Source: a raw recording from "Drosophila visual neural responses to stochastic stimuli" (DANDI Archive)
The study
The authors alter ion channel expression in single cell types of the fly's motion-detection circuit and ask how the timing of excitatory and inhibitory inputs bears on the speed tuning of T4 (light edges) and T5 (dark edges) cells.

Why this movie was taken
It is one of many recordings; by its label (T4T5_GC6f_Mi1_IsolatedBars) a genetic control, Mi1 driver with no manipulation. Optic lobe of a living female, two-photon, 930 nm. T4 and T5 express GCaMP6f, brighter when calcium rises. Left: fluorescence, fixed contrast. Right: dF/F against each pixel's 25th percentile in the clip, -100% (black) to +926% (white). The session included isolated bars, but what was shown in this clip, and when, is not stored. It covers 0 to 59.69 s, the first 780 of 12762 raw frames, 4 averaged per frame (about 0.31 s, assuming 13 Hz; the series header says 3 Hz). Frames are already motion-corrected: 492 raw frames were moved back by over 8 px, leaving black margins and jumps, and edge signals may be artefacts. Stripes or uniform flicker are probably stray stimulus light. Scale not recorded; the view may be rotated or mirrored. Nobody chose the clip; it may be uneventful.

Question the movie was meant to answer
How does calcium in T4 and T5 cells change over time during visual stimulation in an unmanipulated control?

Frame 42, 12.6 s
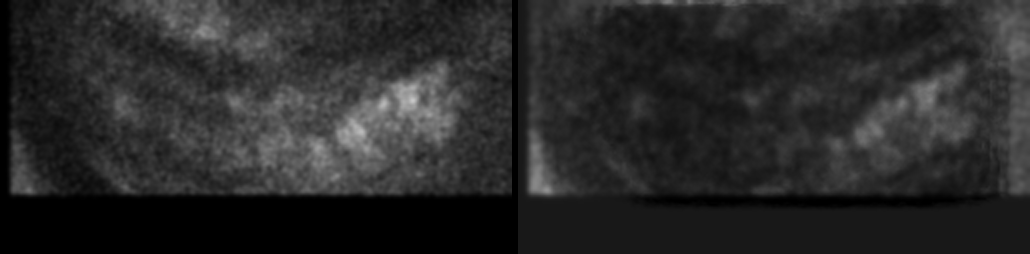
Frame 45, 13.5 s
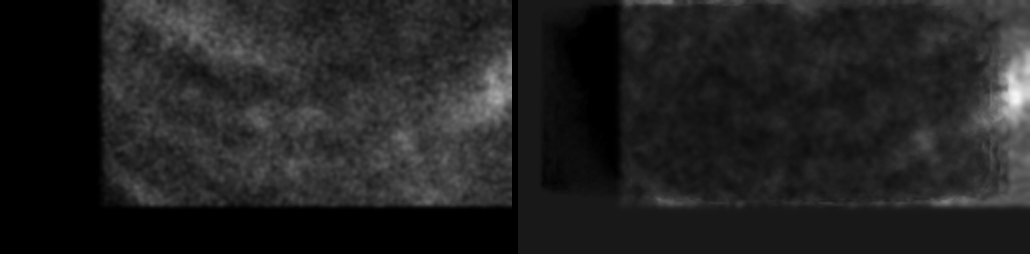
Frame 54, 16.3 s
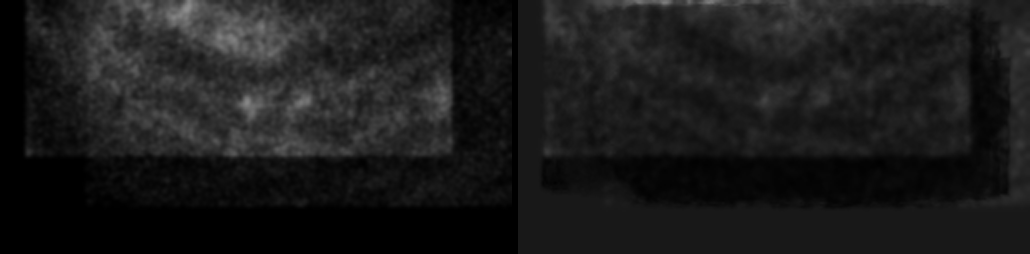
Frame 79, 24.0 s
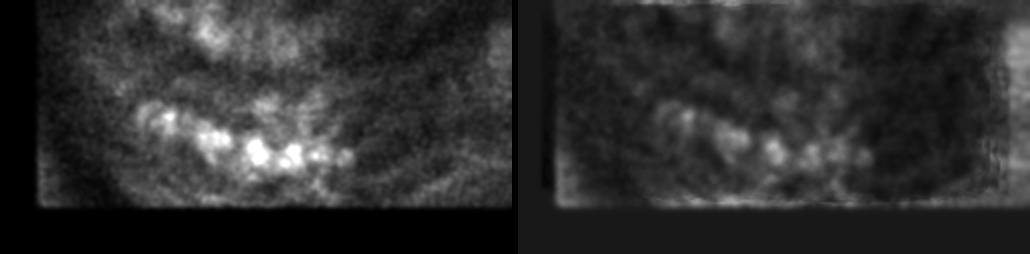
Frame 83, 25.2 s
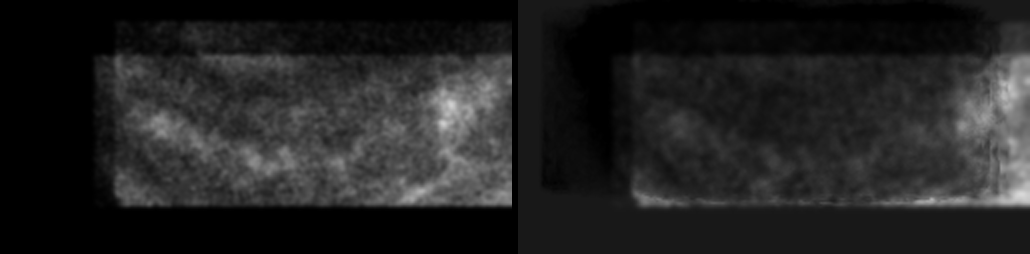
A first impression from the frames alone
The band inside the dark strip may be T5 dendrites in the lobula, which would let this movie separate T5-driven from T4-driven waves. Seen: the inner band brightens as a patch in register with active terminals across the strip at 46.5 s (second reverse wave) and at 10.2-11.7 s. At 34.5-34.8 s, during the equally strong first reverse wave, it stays low. Established knowledge: T5 dendrites lie in lobula layer 1, which faces the lobula plate across a gap, and lobula plate layer 1 is the layer nearest that gap. Inference: the dark strip may be this gap, so the inner band would be T5 dendrites and the strip-side and next bands would be lobula plate layers 1 and 2. The second reverse wave would then be a dark edge (T5) and the first a light edge (T4). The notes treat all bands as terminals. Resting indicator in the inner band and focus changes make the forward waves ambiguous.

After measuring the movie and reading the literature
Inner band follows one sweep, not another
In this fly, a glowing band across a dark gap lit up with one sweep of activity but not with a stronger earlier sweep in the same direction, which would fit the input branches of dark-edge-detecting cells, but only two of the five other flies repeated this and the identity of the band was never tested directly.

First, what could not be tested. There is no stimulus log, z-stack, T4-only or T5-only fly, and only one sweep of each kind, so neither the identity of the band nor the polarity of any sweep was tested directly. Repetition in other flies was mixed.

T4 and T5 cells send axons to the same four lobula plate layers but gather input in different places: T4 in the deepest medulla, T5 in the first layer of the lobula. The first reader proposed that the band across the dark strip is the T5 dendrite layer.

Four sweeps cross the view: two rightward in the second band, two leftward in the band beside the strip. In the second leftward sweep the inner band rises as the wave passes (0.60 dF/F, 15 of 16 columns). In the first, with a brighter strip-side wave, it does not (0.02, 6 of 16). A separately fitted curve agrees: 0.31 [0.17, 0.42] against 0.00 [-0.06, 0.06]. Spill of light does not explain this. Cruder measures separate the two sweeps less well (0.20 against 0.13), and the inner peak times do not follow the wave column by column. The patch at 10.2-11.7 s is stationary and precedes its wave, so one of the three named moments fails.

All five other movies show events near the same times. The inner region prefers the second leftward sweep in 3 of 6 flies including this one, and the second rightward sweep in 2 of 6. One fly shows no preference; two show one contrast the other way (-0.26 each). In those three I could not identify the inner band independently. A side region prefers sweeps one and three in the 4 flies measured, cleanly in one; the boxes were chosen after seeing the maps.

The best single account is that sweeps two and four are dark edges, and the inner band is T5 dendrites, facing the lobula plate across the chiasm. I put it at about 60%. Focus change, medulla dendrites or another plate layer remain possible. The excerpt, the averaging of four raw frames and motion correction limit the evidence, and could change the size of the effect.

If right, it is expected biology: T5 dendrites in the lobula have been imaged responding to dark bars, and mixed terminals are already separated with light and dark edges. The source's full text could not be opened; its abstract is silent on this. What would be new is only a practical and untested idea: using dendritic bands to label edge polarity when the stimulus record is missing.

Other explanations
1. Focus or brain motion, or partial loss of frames, brightens the inner band in E4. For: one wave of each kind, large corrections, frame 150 nearly lost, inner peak times do not follow E4 column by column. Against: the E4 bump holds with frame 150 excluded, and frame-centred tracking exceeds the reversed path in E4: main 0.15 v 0.01, 15982800 0.81 v 0.06, 15982794 0.58 v -0.11. About 12%.
2. The inner band is medulla M10 (T4 dendrites), with polarities swapped. For: neither anatomy nor polarity is recorded. Against: it runs parallel to and in register with the plate across a gap, as lobula does, and a side region has the opposite preference. About 10%.
3. Another lobula plate layer. For: T4/T5 terminals form parallel bands, and three flies lack the parity. Against: terminals of both cell types should follow light and dark edges of their direction; the main inner band ignores E3, and in two flies the preference crosses direction. About 10%.
4. Optical spread from the strip-side band. Against: the brighter E3 gave no inner bump in the main fly. It may account for odd-event signal in other flies. About 3%.
Other or mixed: about 5%.

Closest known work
Nearest: PMC8371135 (passages opened): T5 dendrites imaged in the lobula with GCaMP6f respond to OFF bars. Same: compartment and polarity. Differs: T5 imaged with receptive-field mapping, not a mixed T4/T5 recording with lobula plate in view. Nothing biological is left as new; what is left is the untested use of such a band as a polarity marker.
PMC8769539 (passages opened): T4/T5 terminals in the lobula plate separated by responses to ON and OFF edges. Same: goal and edge stimuli. Differs: known polarity, terminals only.
PMC5582866 (passages opened): T4 ON, T5 OFF; where the dendrites lie; layer directions. Differs: does not infer polarity from a dendritic band.
PMC6797552 (passages opened): EM anatomy of the second optic chiasm. Same: anatomy invoked. Differs: no activity.

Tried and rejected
Inner peak frame per column: r 0.33 with x in E4, opposite in sign to the wave; dropped as too noisy, but it went against the reading. Frame-centred sliding null: E4 only 94th percentile, E3 81st, null contaminated by the other waves; replaced by pre/post bumps and quiet-period nulls. Forward against reversed tracking fails for main E1 (0.15 v 0.22) and 15983432 E3 (0.08 v 0.12). Pixelwise even-only maps: weak in most flies, including main, and the main left inner band appeared in the E1/E2 map instead. Profile script crashed, rerun as a check. Screen-darkening step before odd events: present before E1 (0.55 after 0.08), absent before E3 (0.23 after 0.34), so not supported.
Excerpting and averaging: only the first 780 of 12762 raw frames are in the clip, so each sweep is seen once; 4 raw frames are averaged, so partly lost frames blend positions and lags under 0.31 s cannot be measured. Single-plane images cannot separate focus from calcium. Display gamma was undone approximately. These could alter the size of the bumps; they do not readily explain a patch that travels with E4 and is absent in the brighter E3, but they are not ruled out. Single raw frames were not available to check.

